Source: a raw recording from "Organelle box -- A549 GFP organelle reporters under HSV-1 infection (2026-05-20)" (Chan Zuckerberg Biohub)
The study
Live A549 human lung adenocarcinoma cells, each well carrying one GFP-tagged organelle marker, were left uninfected or infected with mCherry-tagged herpes simplex virus 1 (HSV-1) at MOI 3 and imaged on a spinning-disk confocal every 3 h.

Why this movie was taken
It is one of nine uninfected control fields (well D4) for the EEA1 marker, to compare with 14 infected fields (well C4). It was not chosen for any event. Top left: GFP-EEA1, marking early endosomes, a maximum projection that may not span the cells' whole depth. Top right: label-free phase reconstructed from brightfield, one plane. Bottom left: the virus's mCherry channel, one plane; no virus was added here. Bottom right: Hoechst (DNA), one plane. There are 8 frames, at 0 to 21 h after virus was added to the infected wells; 0.349 µm per pixel. Cells can move, divide or detach unseen between frames. Fluorescence is reduced in size, with fixed contrast and gamma 0.7; the brightest parts can saturate. Bleaching, drift and focus are uncorrected. Fields of one well may overlap and are not independent replicates.

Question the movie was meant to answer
Without virus, how do the early endosome signal, the cells and their nuclei look over 21 h, and what, if anything, changes?

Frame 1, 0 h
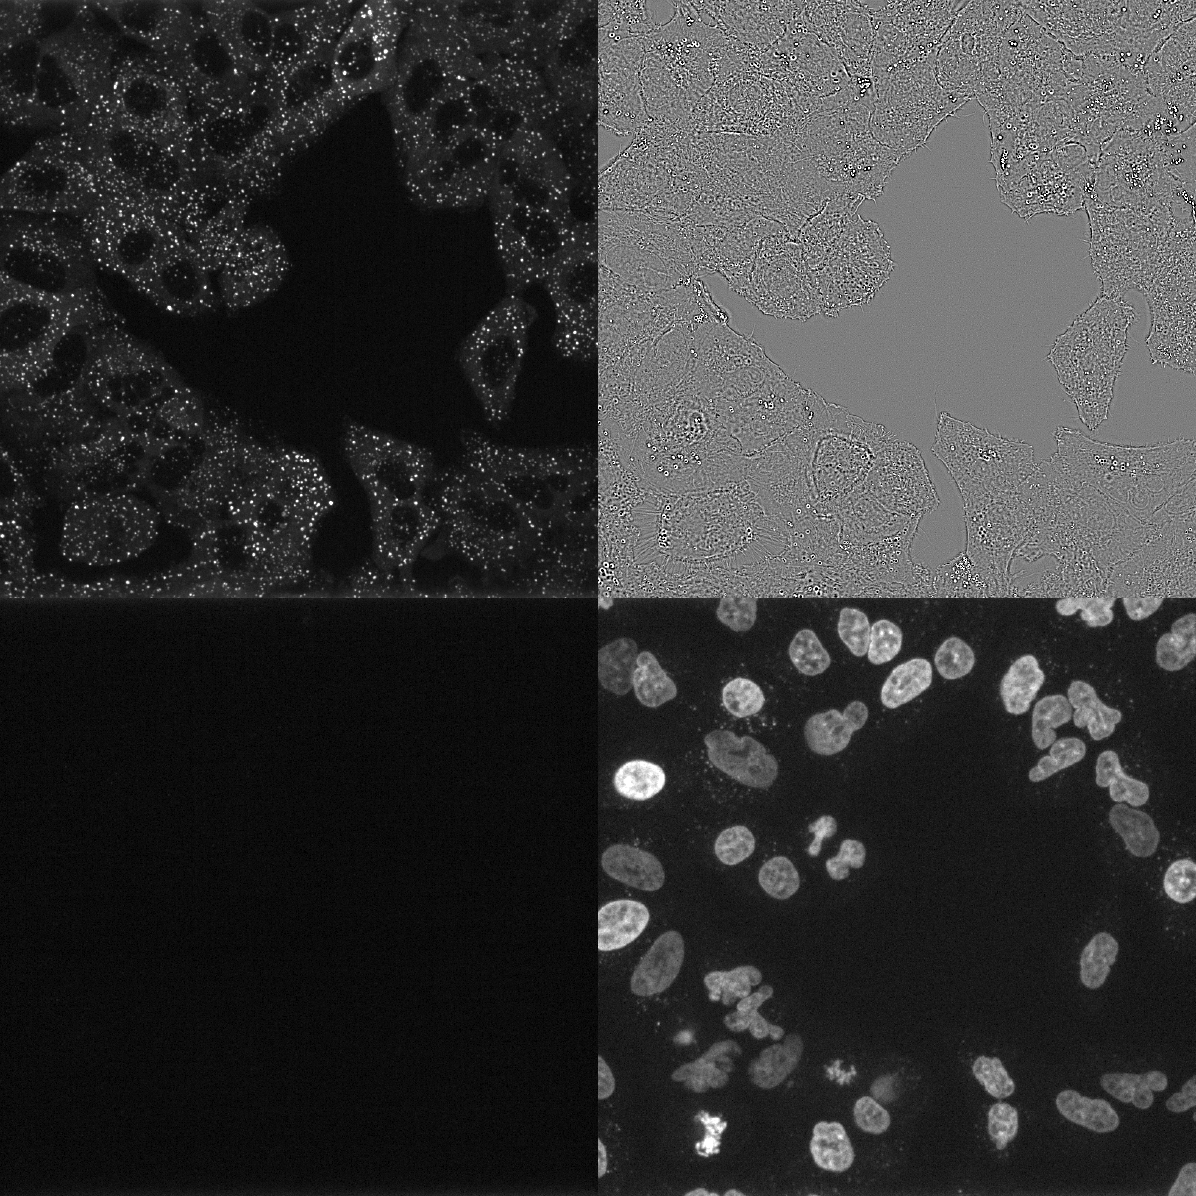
These A549 cells form an epithelial sheet that continually takes up membrane and cargo by endocytosis. EEA1 is known to be recruited to early endosomes by Rab5 and the lipid PI3P, where it tethers vesicles so they can fuse before cargo is recycled or sent toward lysosomes (PMC12162657). The infected wells ask whether HSV-1 disturbs this compartment; this field supplies the drift that growth, crowding and imaging cause on their own.

At the start, the early endosomes are dispersed: each cell holds many discrete GFP-EEA1 puncta over a dimmer haze, probably the unbound cytosolic pool, while interphase nuclei are excluded. Puncta brightness differs between cells, which may reflect expression level or cell thickness. The cells are flat and joined around a large open space, with one nearly isolated cell hanging into it by a narrow contact with the cell above, so the sheet has room to spread.

The population is cycling. Near the lower left, a rounded cell held by retraction fibres has condensed chromosomes and no dark nuclear hole, consistent with mitosis after envelope breakdown, and its puncta remain separate. A second condensed figure lies nearby. Many interphase nuclei are lobed or notched, so irregular shape here cannot be blamed on virus. The mCherry channel is empty, as expected.

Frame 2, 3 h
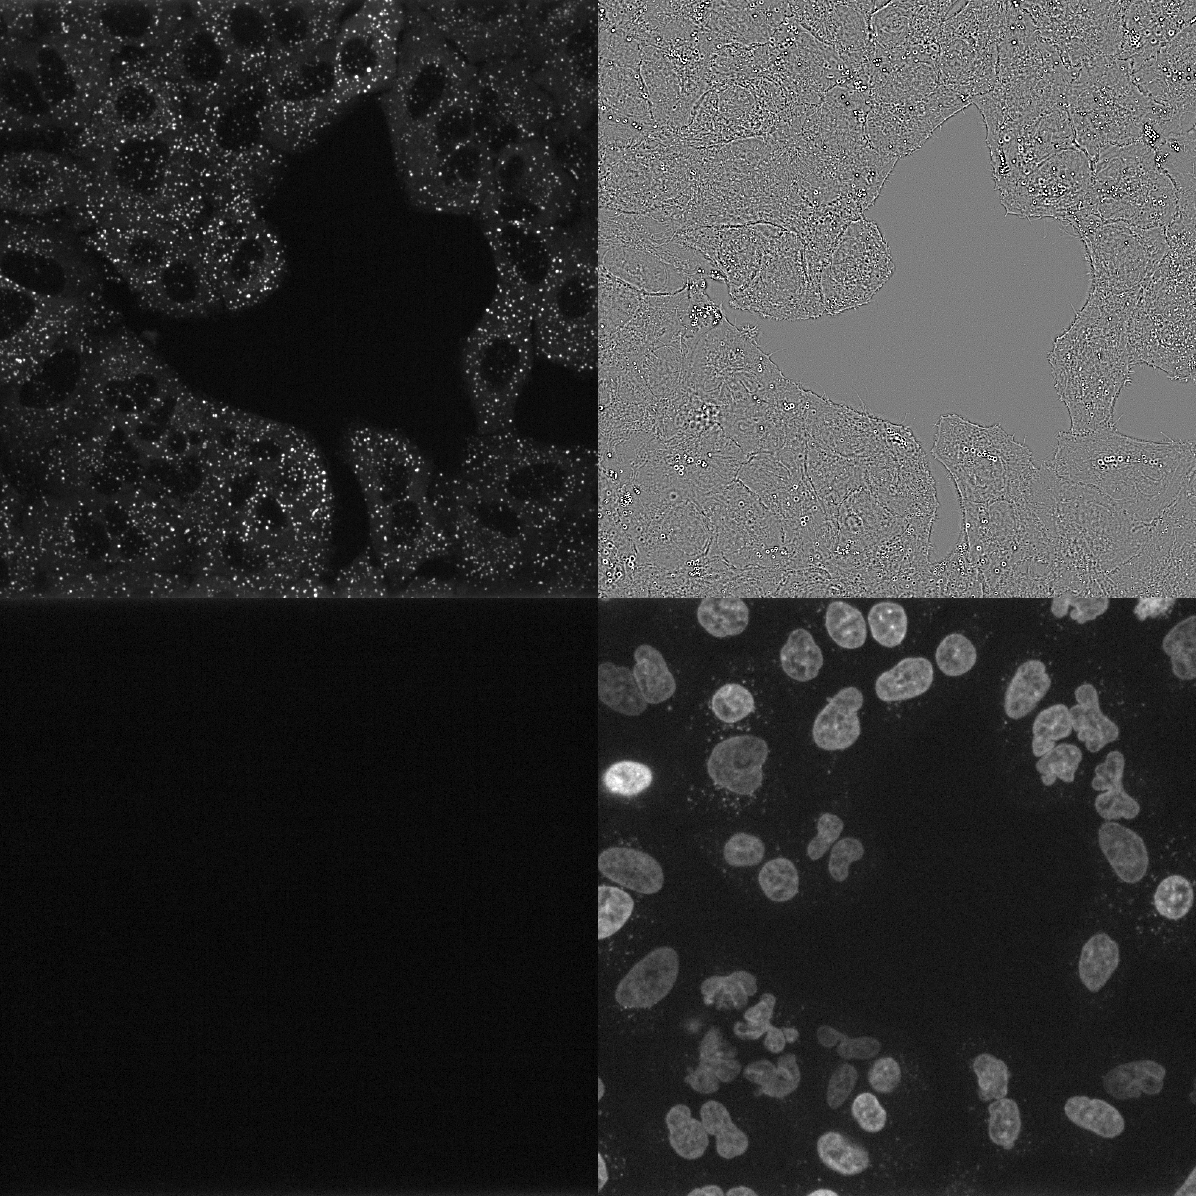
Both dividing cells appear to have completed mitosis. The lower-left condensed chromosomes are replaced by a close pair of decondensed, lobed nuclei, and the rounded cell has flattened into the sheet. A dimmer pair now lies near the second condensed figure, making those nuclei its likely daughters, although separation itself fell between frames. Nuclear exclusion of GFP-EEA1 has returned at the first site, consistent with rebuilt envelopes.

The sheet is reconnecting around the gap: the nearly isolated cell has broadened its narrow contact above and spread down to meet the neighbour below, which cuts off a separate pocket of open space at the right margin, and several edges look smoother. Protrusion and adhesion probably drive this, yet most of the opening remains.

Early endosomes stay numerous and dispersed, including around the new nuclei, so their steady-state organization persists through division and spreading. Some interphase nuclei changed contour, such as one whose bud became less distinct, perhaps as the cytoskeleton reshaped them. Many nuclei are dimmer, by about a quarter overall; bleaching, dye loss or focus could explain that. mCherry remains absent.

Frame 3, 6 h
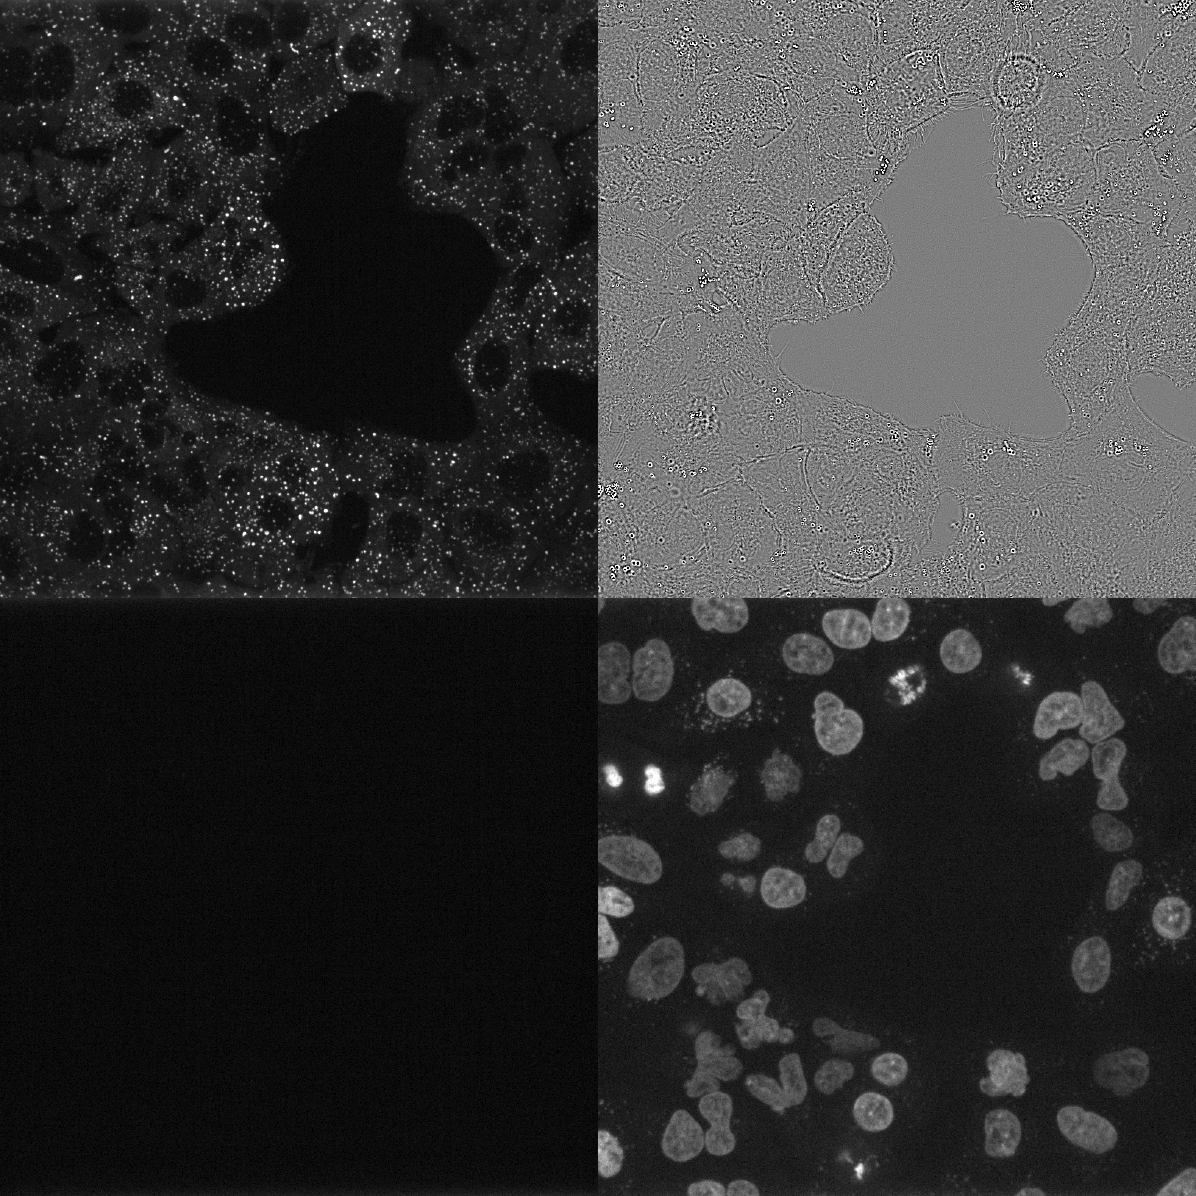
The sheet is now dividing in several places while it closes its gaps. At the left margin, the nucleus that was unusually bright at 3 h has become two separated, compact chromatin masses, consistent with late anaphase or telophase. Near the upper edge of the opening, one cell's chromosomes form a ring, the typical prometaphase arrangement around a spindle. Two other cells, at the upper right of the opening and near the bottom, have small condensed figures and rounded phase outlines, probably also mitotic. Nuclear pairs replace about four former single nuclei, probably two at left-centre, one at the left margin and one along the right flank, suggesting divisions completed between frames.

Spreading cells have bridged the mouth of the deep cleft below the opening and the notch beside the formerly isolated cell, leaving a small hole under the first bridge and a continuous lower margin. The narrow left inlet has filled too, but the main opening persists.

Early endosomes remain discrete and dispersed, with cell-to-cell brightness differences, so EEA1 recruitment appears largely maintained. mCherry stays absent; these chromatin changes therefore reflect normal cycling.

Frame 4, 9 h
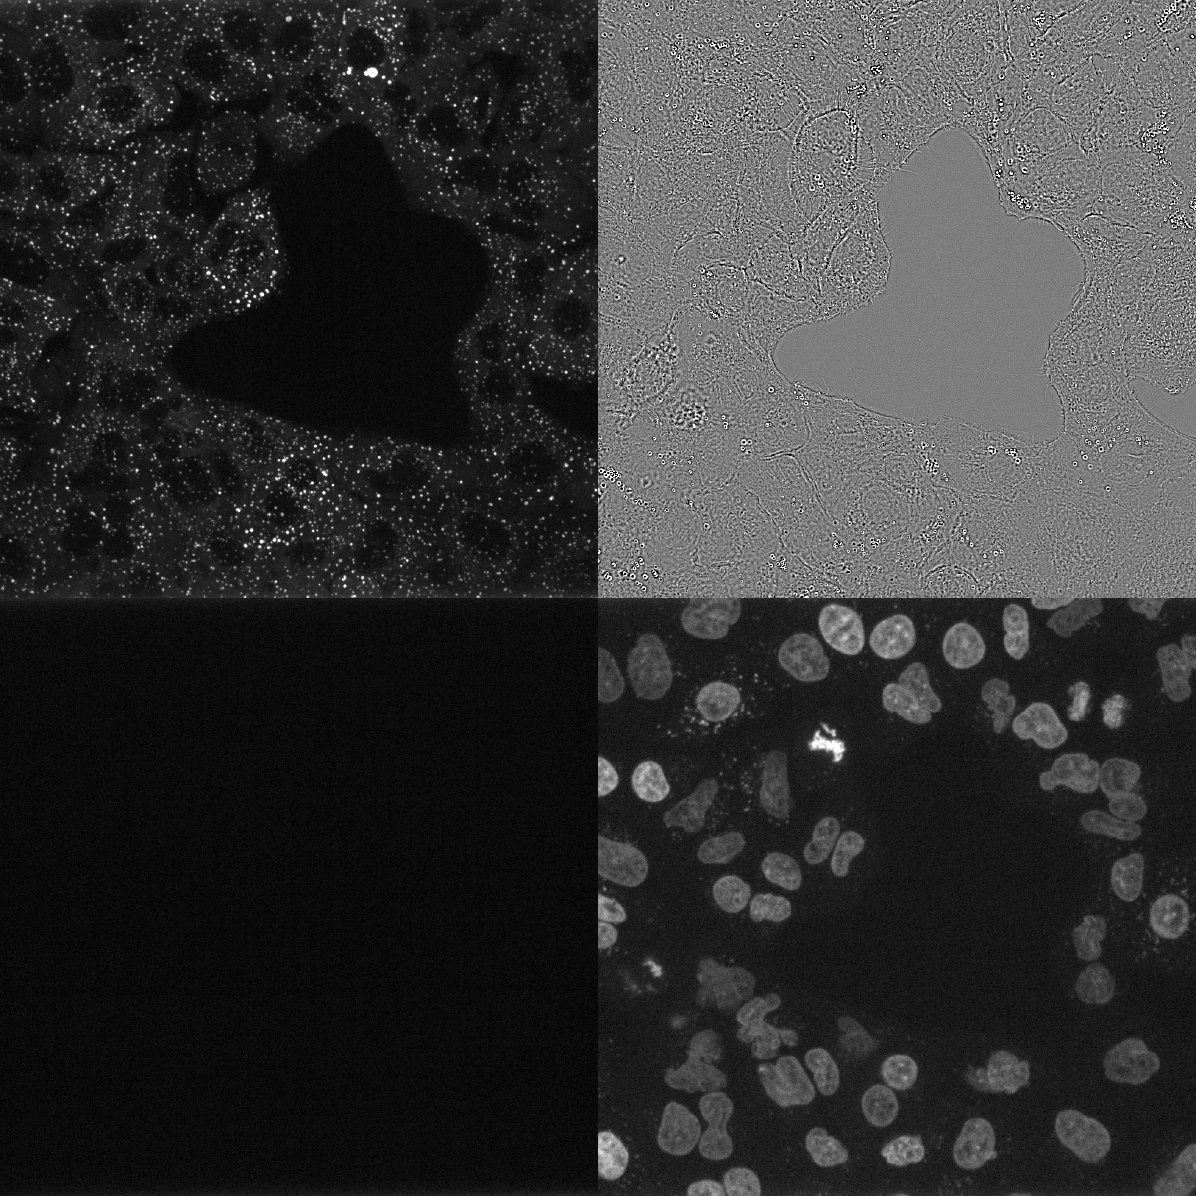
Several divisions seen at 6 h appear to have finished, while new cells have entered mitosis. The late-anaphase masses at the left margin are now two rounded, decondensed nuclei; a close lobed pair replaces the prometaphase ring, and a separated pair flanks the bottom condensed figure's former site. On the right flank, one nucleus and its EEA1-free hole have become two, so that cell probably divided entirely between frames. At the upper right, a former interphase nucleus has given way to two parallel compact chromatin masses about 13 µm apart, consistent with telophase. Left of the opening, a previously budded interphase nucleus has condensed into an irregular plate with a few outlying chromosomes, consistent with prometaphase. Its rounded cell retains small EEA1 puncta but has lost the nuclear hole. Another large nucleus at far left is now a small condensed figure, probably mitotic, though death is possible.

The sheet has sealed the small lower hole and filled the opening's upper tip, presumably by spreading. Early endosomes remain dispersed overall; one new, very bright EEA1 clump near the top could be clustered or enlarged endosomes, or debris. mCherry stays absent.

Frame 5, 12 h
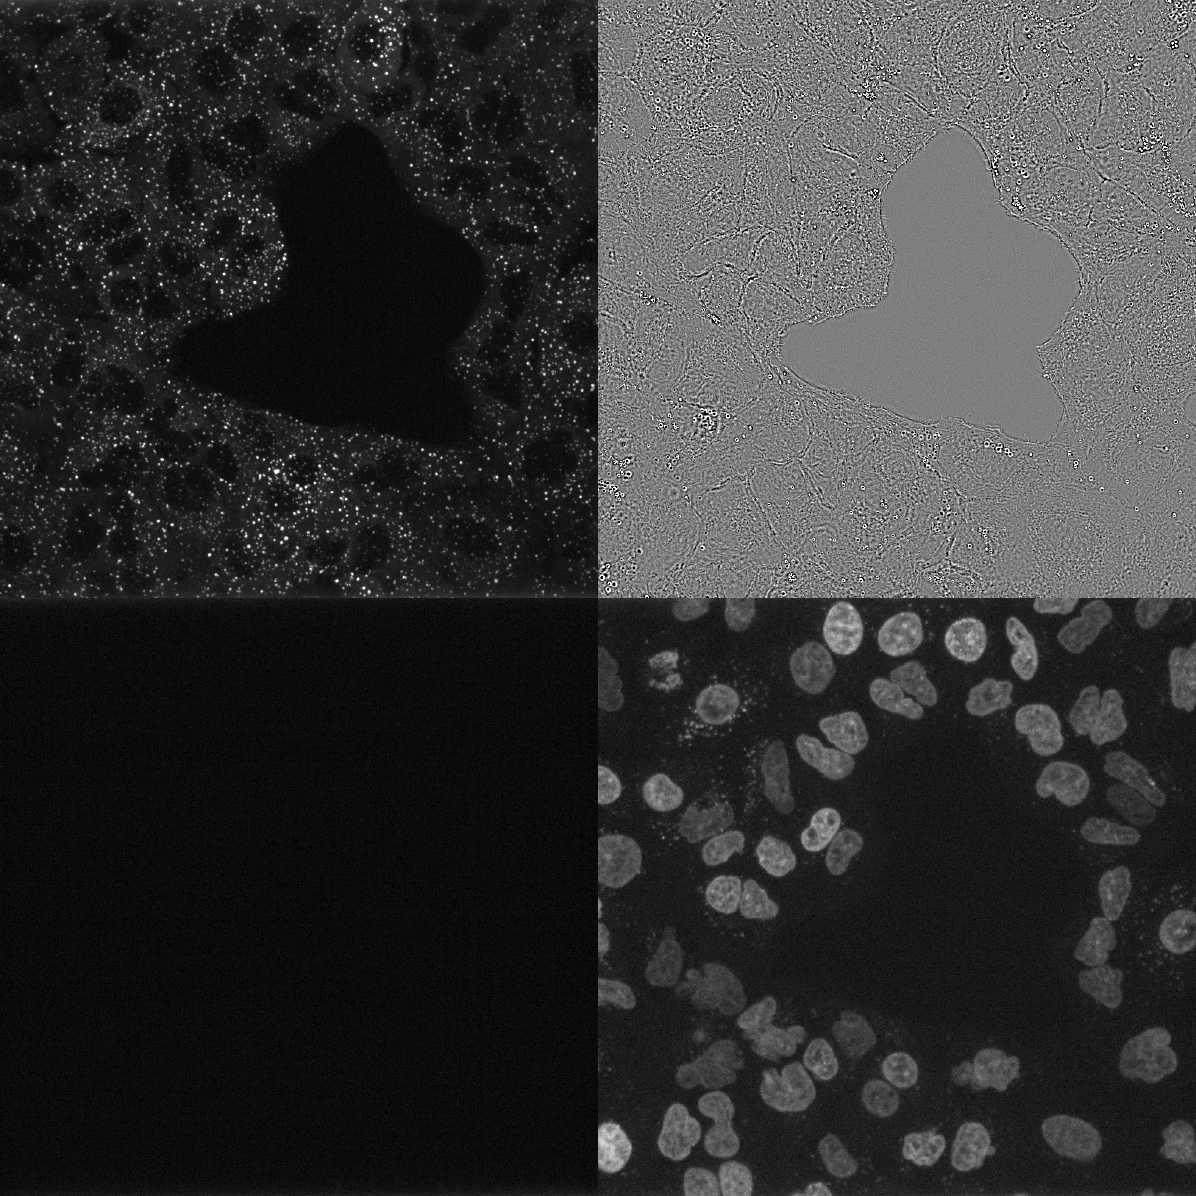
The sheet keeps dividing and filling smaller spaces. Left of the opening, the prometaphase cell has probably finished mitosis: two decondensed nuclei lie at its former site, EEA1-free holes have returned, and its rounded body has flattened. On the upper right, the telophase pair is now two larger, adjacent nuclei, consistent with decondensation and daughter-cell respreading. The small condensed figure at far left has given way to dim interphase nuclei as that cell flattened, favouring mitosis over death. At upper left, a former interphase nucleus is now a clumped, ring-like figure without an EEA1-free hole, probably prometaphase.

Cells have filled most of the separate gap at the right margin, leaving a slit. The main opening also lost about 5% of its area, much as in the previous interval, by small advances along several edges that hardly change its outline, so closure continues.

Early endosomes remain dispersed. The exceptional EEA1 clump is gone. The bright separate puncta in the cell beside its former site were there from the start, so nothing shows that the clump broke up into them; debris leaving, or clustered endosomes separating, both remain possible. mCherry remains absent.

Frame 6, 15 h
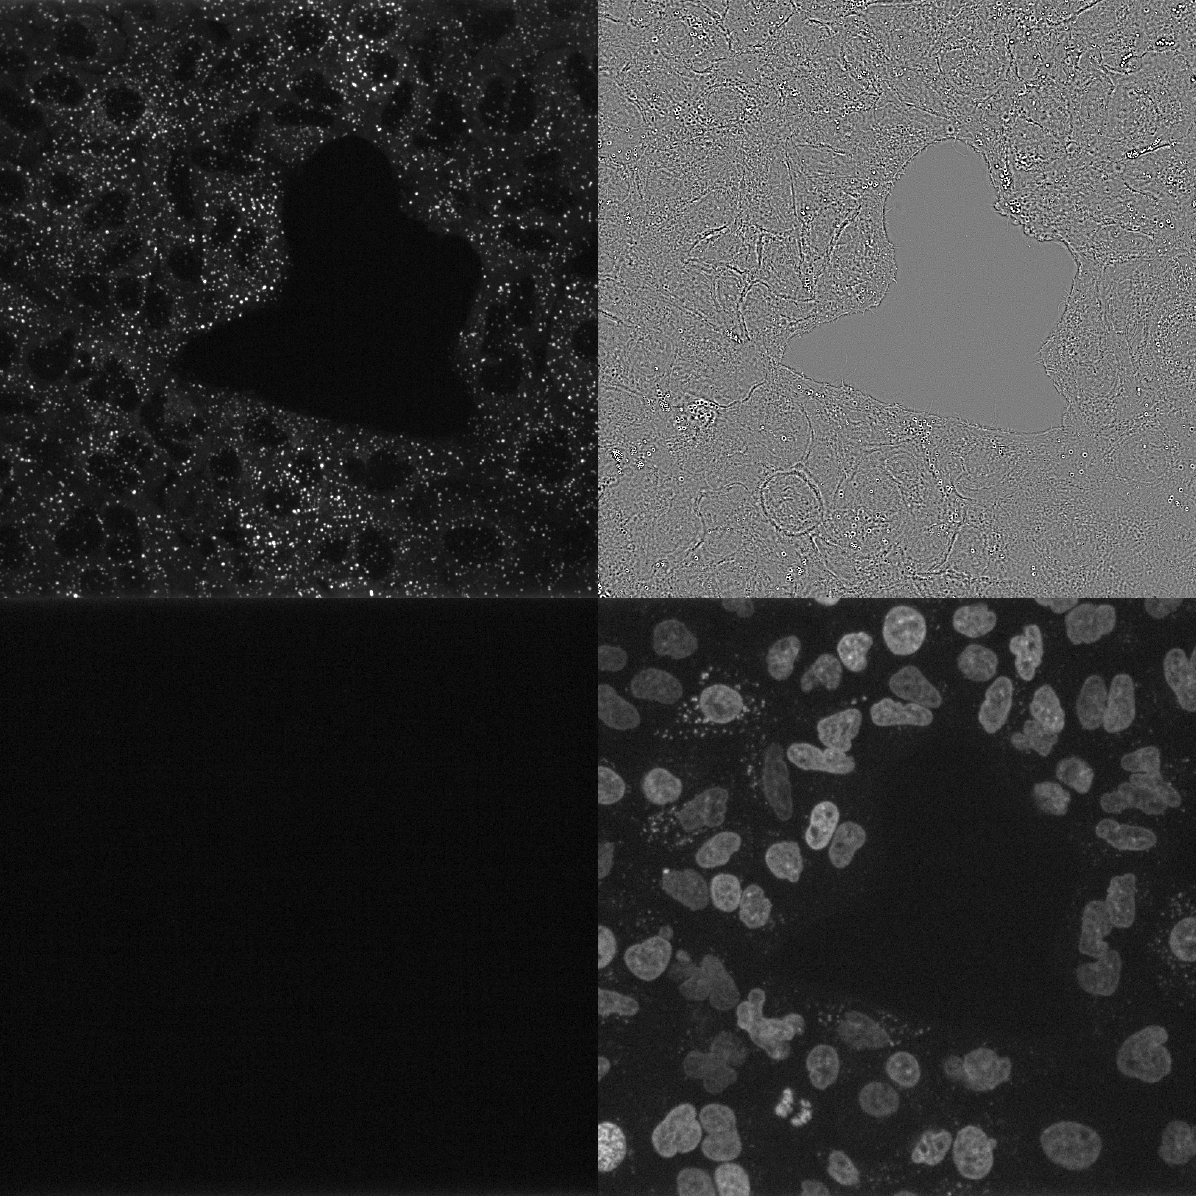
The sheet keeps cycling around its gap. At upper left, the likely prometaphase cell has finished mitosis: two decondensed nuclei replace its chromatin ring, and EEA1-free holes have returned. Pairs of smaller nuclei also replace single ones near the top and at the gap's upper-right shoulder, so those cells probably divided between frames. One of them is the cell with unusually bright EEA1 puncta at the top edge, and bright puncta now surround both of its likely daughters. Near the bottom, a notched interphase nucleus has become clumped chromosomes inside a rounded cell without an EEA1-free hole, consistent with prometaphase.

The gap lost another 8% or so of its area, with cells advancing a little along almost every edge, so closure is gradual but has not stopped; most of it remains open.

Early endosomes remain dispersed and discrete. Hoechst puncta surround several interphase nuclei, as they have since 0 h, and are now brighter around the upper-left nucleus and newly clear near the lower margin. These may be dye trapped in lysosomes, mitochondrial DNA or autofluorescence; without added virus and with mCherry absent, such puncta alone cannot indicate infection.

